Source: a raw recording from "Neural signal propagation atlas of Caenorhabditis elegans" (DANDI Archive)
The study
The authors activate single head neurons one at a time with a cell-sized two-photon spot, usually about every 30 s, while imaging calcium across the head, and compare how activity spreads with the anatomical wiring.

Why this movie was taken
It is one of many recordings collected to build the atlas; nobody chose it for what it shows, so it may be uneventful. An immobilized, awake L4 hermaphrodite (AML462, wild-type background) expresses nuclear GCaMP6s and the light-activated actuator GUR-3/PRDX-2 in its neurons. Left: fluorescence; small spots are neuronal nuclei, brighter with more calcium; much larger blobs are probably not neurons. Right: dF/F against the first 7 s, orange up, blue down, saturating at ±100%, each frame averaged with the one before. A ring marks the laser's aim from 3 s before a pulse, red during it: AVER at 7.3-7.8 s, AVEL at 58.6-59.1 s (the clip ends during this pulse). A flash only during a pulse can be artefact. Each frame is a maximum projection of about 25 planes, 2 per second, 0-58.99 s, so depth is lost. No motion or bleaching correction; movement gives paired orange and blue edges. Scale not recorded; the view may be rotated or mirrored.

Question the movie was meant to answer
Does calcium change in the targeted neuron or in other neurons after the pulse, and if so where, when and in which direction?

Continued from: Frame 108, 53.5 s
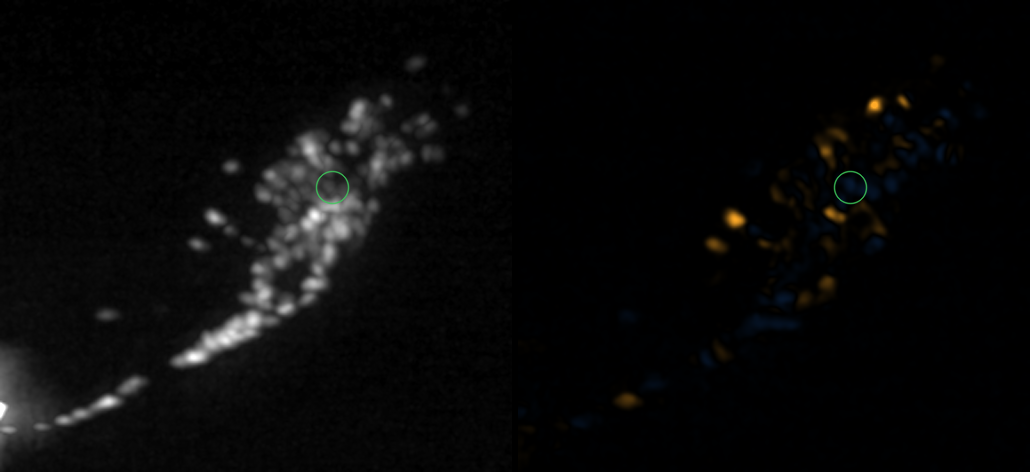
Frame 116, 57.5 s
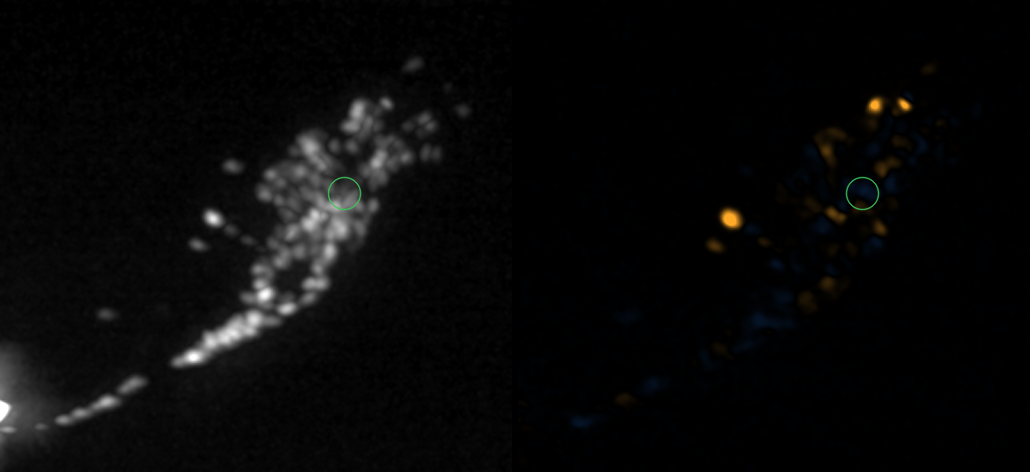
The short row's outer-end neuron carries a real calcium rise. It weakens at 54.0 s, recovers by 54.5 s and stays near three times its resting brightness through 57.5 s, while the surrounding ganglia are steadier than before. That persistence favours depolarization with calcium entry, although the quick dip shows that displacement still distorts its signal. The rise began at about 40 s, over 30 s after AVER's pulse, so it is most likely spontaneous. It exceeds the same cell's response after that pulse.

The small anterior nucleus beside the sustained anterior neuron, probably the cell active around AVER's pulse, also stays about twofold above rest and strengthens at the end, so these two neurons have again become active together. The sustained anterior neuron holds its plateau. The neuron just posterior to AVER's target and the one level with AVER are past their peaks. The motor neuron file remains patchily dim, without clear recruitment.

The laser's aim moves to AVEL by 56.0 s, still before the pulse. AVEL's target is about a quarter dim, with faint brightening only at its rim, so no nuclear calcium rise is evident beforehand. Any apparent follower must now stand out from this ongoing activity.

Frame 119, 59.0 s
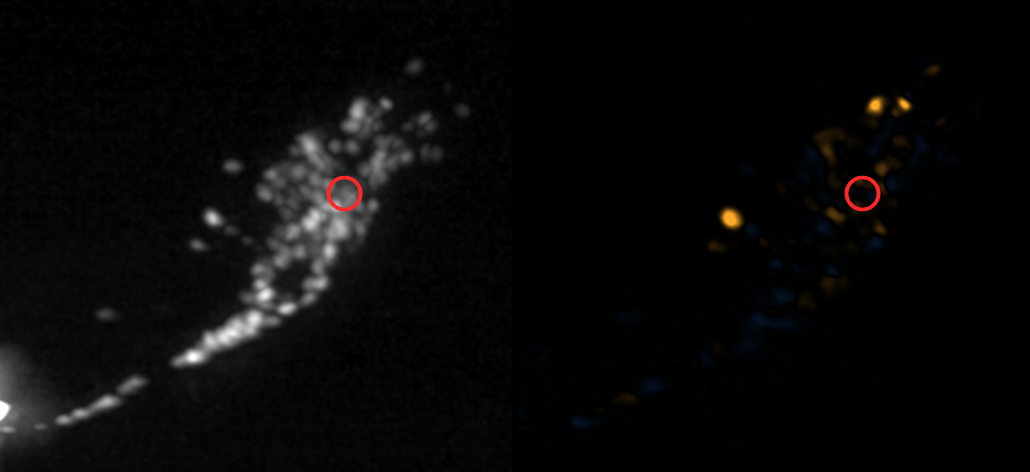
AVEL is now being driven, but its nucleus shows no clear calcium rise before the recording ends. The slight dimming in its target fades during the pulse, leaving only faint brightening near the rim, unlike AVER's obvious flash. This small reversal could be weak laser-excited fluorescence, early calcium entry or slight displacement. With less than half a second of stimulation, GCaMP6s's lag leaves too little time to tell whether AVEL depolarized, let alone whether followers respond.

The ongoing activity continues unchanged through the pulse onset. The short row's outer-end neuron stays strongly elevated, strengthening the case for calcium over displacement, while a separate nucleus beside it fades. The sustained anterior neuron and its close neighbour also hold high signals, all of which predate AVEL's pulse. A faint brightening at the anterior tip is too small and accompanied by too slight a shift to call a response. The motor neuron file remains patchily dim, without recruitment.

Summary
The worm's head neurons form a connected network that signals mainly by graded potentials, and nuclear GCaMP6s reports their calcium with a lag. AVER flashed during its pulse (7.3-7.8 s) but lost that signal at once, so it was mostly laser-excited fluorescence. A neuron immediately beside AVER brightened by about a third within the pulse's volume, stayed up and kept rising to about 13 s. A few scattered neurons followed: an isolated posterior neuron and its companion (8.5-9.5 s) and one in the ganglion behind AVER (from 10.5 s). Other cells then took over: an anterior neuron rose from about 15 s, more than tripled its signal by 21 s and then declined only slowly, and the inner neuron of the short posterior row rose at 26-30.5 s and faded by 53 s.

From about 40 s a second set built up gradually. The isolated posterior neuron, which is the row's outer-end cell, became active again, as did the small anterior nucleus from about 48 s; their calcium rose together both times. Movement distorted single volumes, especially at 45-54 s. The motor neuron file showed no clear recruitment; one ventral cord nucleus brightened by up to a third late on while others dimmed.

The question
Partly answered. AVER showed no sustained rise: its flash at 7.5 s was gone by 8.0 s, and its nucleus then dimmed, by about a fifth at 16-26 s and a quarter or more after 40 s. Elsewhere in this dataset, ADEL and SMDDL did rise after their flashes, so such a response would be detectable. The neuron beside AVER increased at once and lasted past 20 s; the isolated posterior neuron, its companion, the ganglion neuron and a flank nucleus increased within about 1-5 s. Rises were most frequent in the first 10 s or so, so these are candidate followers. However, the small anterior nucleus began rising at 6.5-7.0 s, before or just at the pulse, and it and the isolated neuron became active together again without a new pulse. One pulse and uncertain activation of AVER therefore prevent a causal claim, and direct stimulation may explain the nearest cell. Later rises are probably spontaneous. Decreases were fewer: besides AVER, a nucleus near the anterior tip lost about 40% by 26-42 s and partly recovered, while the typical nucleus barely changed. This may be falling calcium, but it was slow, already drifting down early, and drift in depth is not excluded, so it is not shown to be inhibition. For AVEL, the movie gives no answer: it ends during the pulse (59.0 s), with only a small reversal of its earlier dimming.

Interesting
1. The responder beside AVER and the rim nucleus both fall within or at the edge of AVEL's later target. One could be AVEL, coupled to AVER or stimulated directly by a slightly missed aim; the responder's immediate onset fits either. Confidence is low to moderate, because depth is lost. Test: identify both cells in the full volumes, repeat with shifted aim, and block synaptic release or gap junctions.

2. The outer-end neuron and the small anterior nucleus are active together at about 8-20 s and again from about 48 s, with the inner row neuron active between (26-50 s). They may follow opposing network states, as RME and AVA neurons show long, opposed activity in other restrained worms (PMC13661047). AVER's pulse may then have arrived as one such state began. Confidence is moderate that the pair covary, low for the alternation, which is seen for one cycle. Test: track all three in long unstimulated recordings.

3. The anterior neuron keeps most of its raised calcium for nearly 40 s. This could reflect plateau potentials, which other C. elegans neurons show (PMC7704255), or persistent input. Confidence in sustained calcium is fairly high; its cause is unknown. Test: identify the cell, silence its inputs, remove calcium channels cell-specifically, or record its voltage.

